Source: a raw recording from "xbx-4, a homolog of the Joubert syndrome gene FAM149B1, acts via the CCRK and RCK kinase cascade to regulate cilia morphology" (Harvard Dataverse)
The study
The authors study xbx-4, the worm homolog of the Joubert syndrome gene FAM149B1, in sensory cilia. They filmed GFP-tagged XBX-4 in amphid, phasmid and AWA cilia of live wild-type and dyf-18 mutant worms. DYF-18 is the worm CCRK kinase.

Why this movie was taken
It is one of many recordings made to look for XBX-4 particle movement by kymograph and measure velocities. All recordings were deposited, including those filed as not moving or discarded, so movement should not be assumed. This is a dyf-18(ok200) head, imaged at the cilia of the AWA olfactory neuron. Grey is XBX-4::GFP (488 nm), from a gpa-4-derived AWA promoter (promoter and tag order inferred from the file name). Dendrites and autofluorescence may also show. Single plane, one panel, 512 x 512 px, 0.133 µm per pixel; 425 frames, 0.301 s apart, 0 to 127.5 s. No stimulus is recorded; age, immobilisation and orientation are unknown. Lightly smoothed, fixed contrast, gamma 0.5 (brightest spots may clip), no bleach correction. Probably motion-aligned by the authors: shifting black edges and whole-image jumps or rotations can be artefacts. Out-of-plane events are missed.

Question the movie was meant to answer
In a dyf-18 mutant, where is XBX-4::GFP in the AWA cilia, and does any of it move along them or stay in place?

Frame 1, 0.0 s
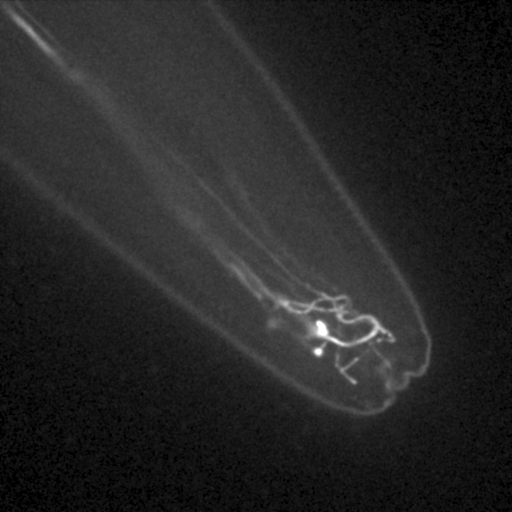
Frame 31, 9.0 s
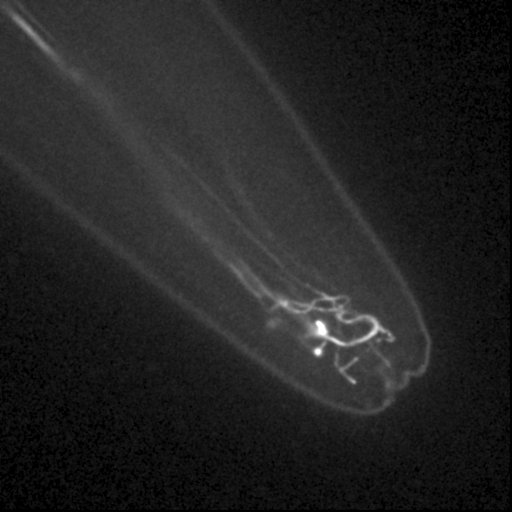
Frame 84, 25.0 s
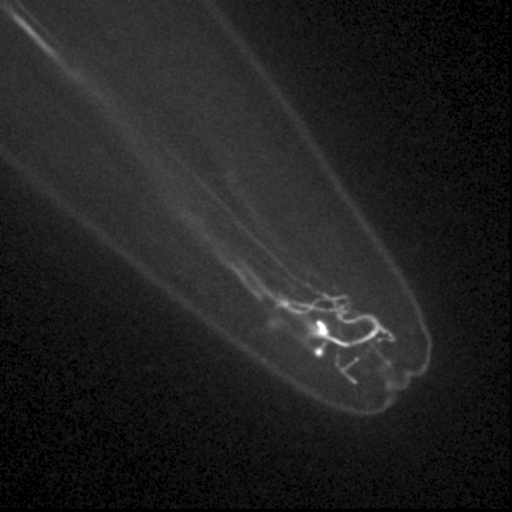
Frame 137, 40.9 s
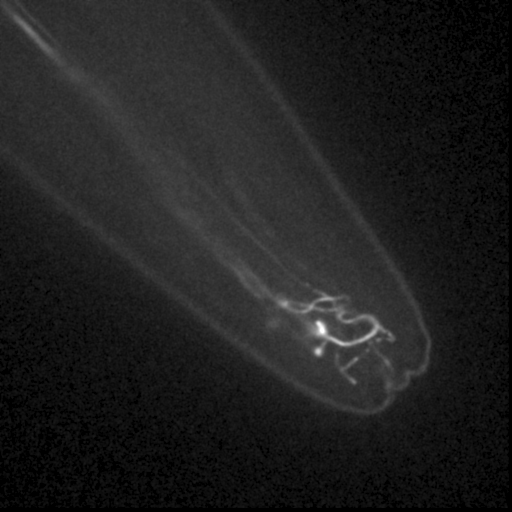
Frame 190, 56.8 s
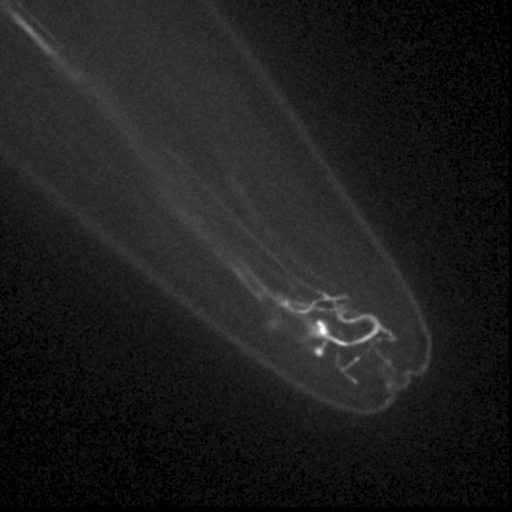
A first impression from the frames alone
XBX-4 packets speed up about two- to threefold with distance from the base. Outgoing packets repeatedly measured about 0.5-0.6 µm/s near the compact body, about 0.7 µm/s along the thick process and about 1.3-1.6 µm/s beyond the front bend, in every interval of the recording. In other amphid cilia kinesin-II alone runs at about 0.5, both kinesins together at about 0.75 and OSM-3 alone at about 1.2 µm/s (PMC3112216), so a slow-to-fast motor handover is a reasonable inference. It would be informative in a branched wing-type cilium lacking DYF-18, a kinase pathway linked to IFT motor control. The motors are not labelled, and tilt of the proximal process could lower its apparent speed.

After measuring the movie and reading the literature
Ciliary cargo packets accelerate along a worm olfactory cilium
In three of three readable recordings of worms lacking the kinase DYF-18, packets of the cilia protein XBX-4 moved faster farther along the AWA smell-neuron cilium, from about 0.5 to about 1.45 micrometres per second in the best one; the cause, and whether normal worms do the same, were not tested.

What cannot be said comes first. No motor is labelled, no motor mutant or z-stack exists, and the two wild-type movies were unreadable. The cause of the effect, and any dependence on DYF-18, are untested.

What is seen: in 3 of 3 readable dyf-18 AWA cilia, XBX-4 packets move faster farther along the cilium. In the main movie, along an 18 µm recurved path, pooled speed rises from 0.53-0.55 µm/s near the compact body, through about 0.7 along the thick process and 1.04 past the bend, to 1.44-1.45 in the upper loop, with non-overlapping intervals between the ends. A second estimator gives the same order throughout the recording. Synthetic uniform motion comes back flat and a synthetic step comes back as a step, so the ramp is not created by averaging. Eleven of eleven packets that could be fitted from 3.5 to 15 µm accelerate, out of 22 candidates; a reversed-time null keeps none.

The pooled gradient repeats in _008 (about 0.45 to 1.3) and _016 (0.85 to 1.38). There, short packet fits do not show acceleration significantly (3 up 3 down and 3 up 1 down; 6 up 4 down), so packet-level acceleration rests on one cilium. Correlation also loses packet identity beyond 12 µm in the main movie.

Could the imaging have produced it? Movies are single-plane projections of a curved path. Hiding a uniform 1.45 would need a 69 degree tilt, about 13 µm of depth per 5 µm in the image, yet the slow process stays sharp and speed rises within single sharp arms of two other animals. Tilt may distort local values but is unlikely to be the whole cause. Light smoothing, gamma and the authors' alignment change brightness or whole-frame position and should not create a position-dependent speed (inference).

The kinesin-II to OSM-3 handover is plausible: the start matches transport in osm-3 mutants (0.55) and the end approaches 1.2-1.3 µm/s (PMC3112216). Yet the end lies somewhat above those values, and the ramp is long. One motor team freed of drag, or meeting a changed track, is not excluded.

The nearest known result is gradual acceleration of trains in phasmid cilia as OSM-3 replaces kinesin-II (PMC11043347). AWA transport was analysed elsewhere only in the proximal stalk (PMC11593760). What is left as new is a position-resolved profile for XBX-4 in AWA cilia of a CCRK mutant. The deposit includes velocities but its paper could not be read, so even this may already be reported.

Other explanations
1. Projection (tilt of the slow part). A uniform 1.45 would need a 69 degree tilt and about 13 µm of depth per 5 µm in plane. FOR: no z-stack exists, and the steepest rise lies near bends. AGAINST: the slow process is sharp, 0.52-0.62 µm wide, and speed also rises within single arms of _016 (width 0.53-0.62) and _008 (0.52-0.81). As whole cause about 4%; partial distortion is likely.
2. One motor team speeding up from less drag or crowding, or a changed microtubule track. FOR: end speed above usual OSM-3 values, no abrupt step. AGAINST: start speed matches kinesin-II alone. Not excluded, about 27%.
3. Different packets in different places, or overlapping processes at the bend. FOR: correlation from 4 µm falls from r=0.67 to 0.28 at 12 µm and is lost at 14-15. AGAINST: 11 of 11 fitted whole-path packets accelerate, though half of the candidates failed the fit. About 6%.
4. Analysis, drift or focus artefact. AGAINST: registration, reverse-time null and synthetic controls. About 3%.

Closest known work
NEAREST: PMC11043347 (opened in passages). Same: C. elegans anterograde trains accelerate gradually as OSM-3 replaces kinesin-II. Different: phasmid cilia with labelled motors and a handover just beyond the transition zone; not AWA, XBX-4 or dyf-18.
PMC3112216 (opened in passages). Same: slow then fast anterograde IFT (0.77, then 1.30 µm/s); motor mutants 0.55 (osm-3) and 1.18 (klp-11). Different: two segment means, XBX-1 and dynein chains.
PMC11593760 (opened in passages). Same: IFT in AWA. Different: OSM-6, analysed only in the proximal stalk.
PMC9391949 (opened): DYF-18 acts upstream of DYF-5 in AWA, which lacks clearly demarcated middle and distal segments; no transport speeds in the part returned.
PMC11217292, PMC6624019, PMC13126320: opened in passages; no matching profile seen.
LEFT AS NEW: a position-resolved speed profile in AWA cilia, for XBX-4, in a CCRK mutant. The unread source paper may contain it.

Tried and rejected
Measurements that failed or went against the reading:
- Free dynamic-programming packet tracking jumped between tracks and hit its speed limit; discarded (13 of 23 nominally accelerating, initial speeds meaningless).
- Long-lag correlation failed beyond 12 µm in the main movie and at most distances in _008, where quasi-periodic traffic gave spurious lags.
- Short-window packet fits: _008 outbound arm 3 up 3 down (ratio 1.00); _008 return arm 3 up 1 down; _016 6 up 4 down (ratio 1.07, p=0.32). Packet-level acceleration is thus not established in those two cilia; the evidence there is the pooled profile.
- _008 intervals are wide, some return-arm values are unstable (CI -0.01 to 1.36 at 35.25 µm) and the return arm is not strictly monotonic (1.28 then 1.10, 1.20, 1.32). The first 18 µm of its path was largely unreadable.
- One uniform-speed synthetic control showed a significant spurious deceleration in 9.5-15.5 µm (6 up 14 down, p=0.03), opposite to the finding.
- _016 right arm: weak scores, 0.66-0.9 with no clear gradient.
- Wild type: forward and reverse scores alike (a check stopped with an error part way). Missing signal, not evidence of absence.
- Main movie, upper strand: packets at about 1.4-1.8 µm/s toward its left end; continuation of the loop or the other AWA cilium is unresolved, so not used.

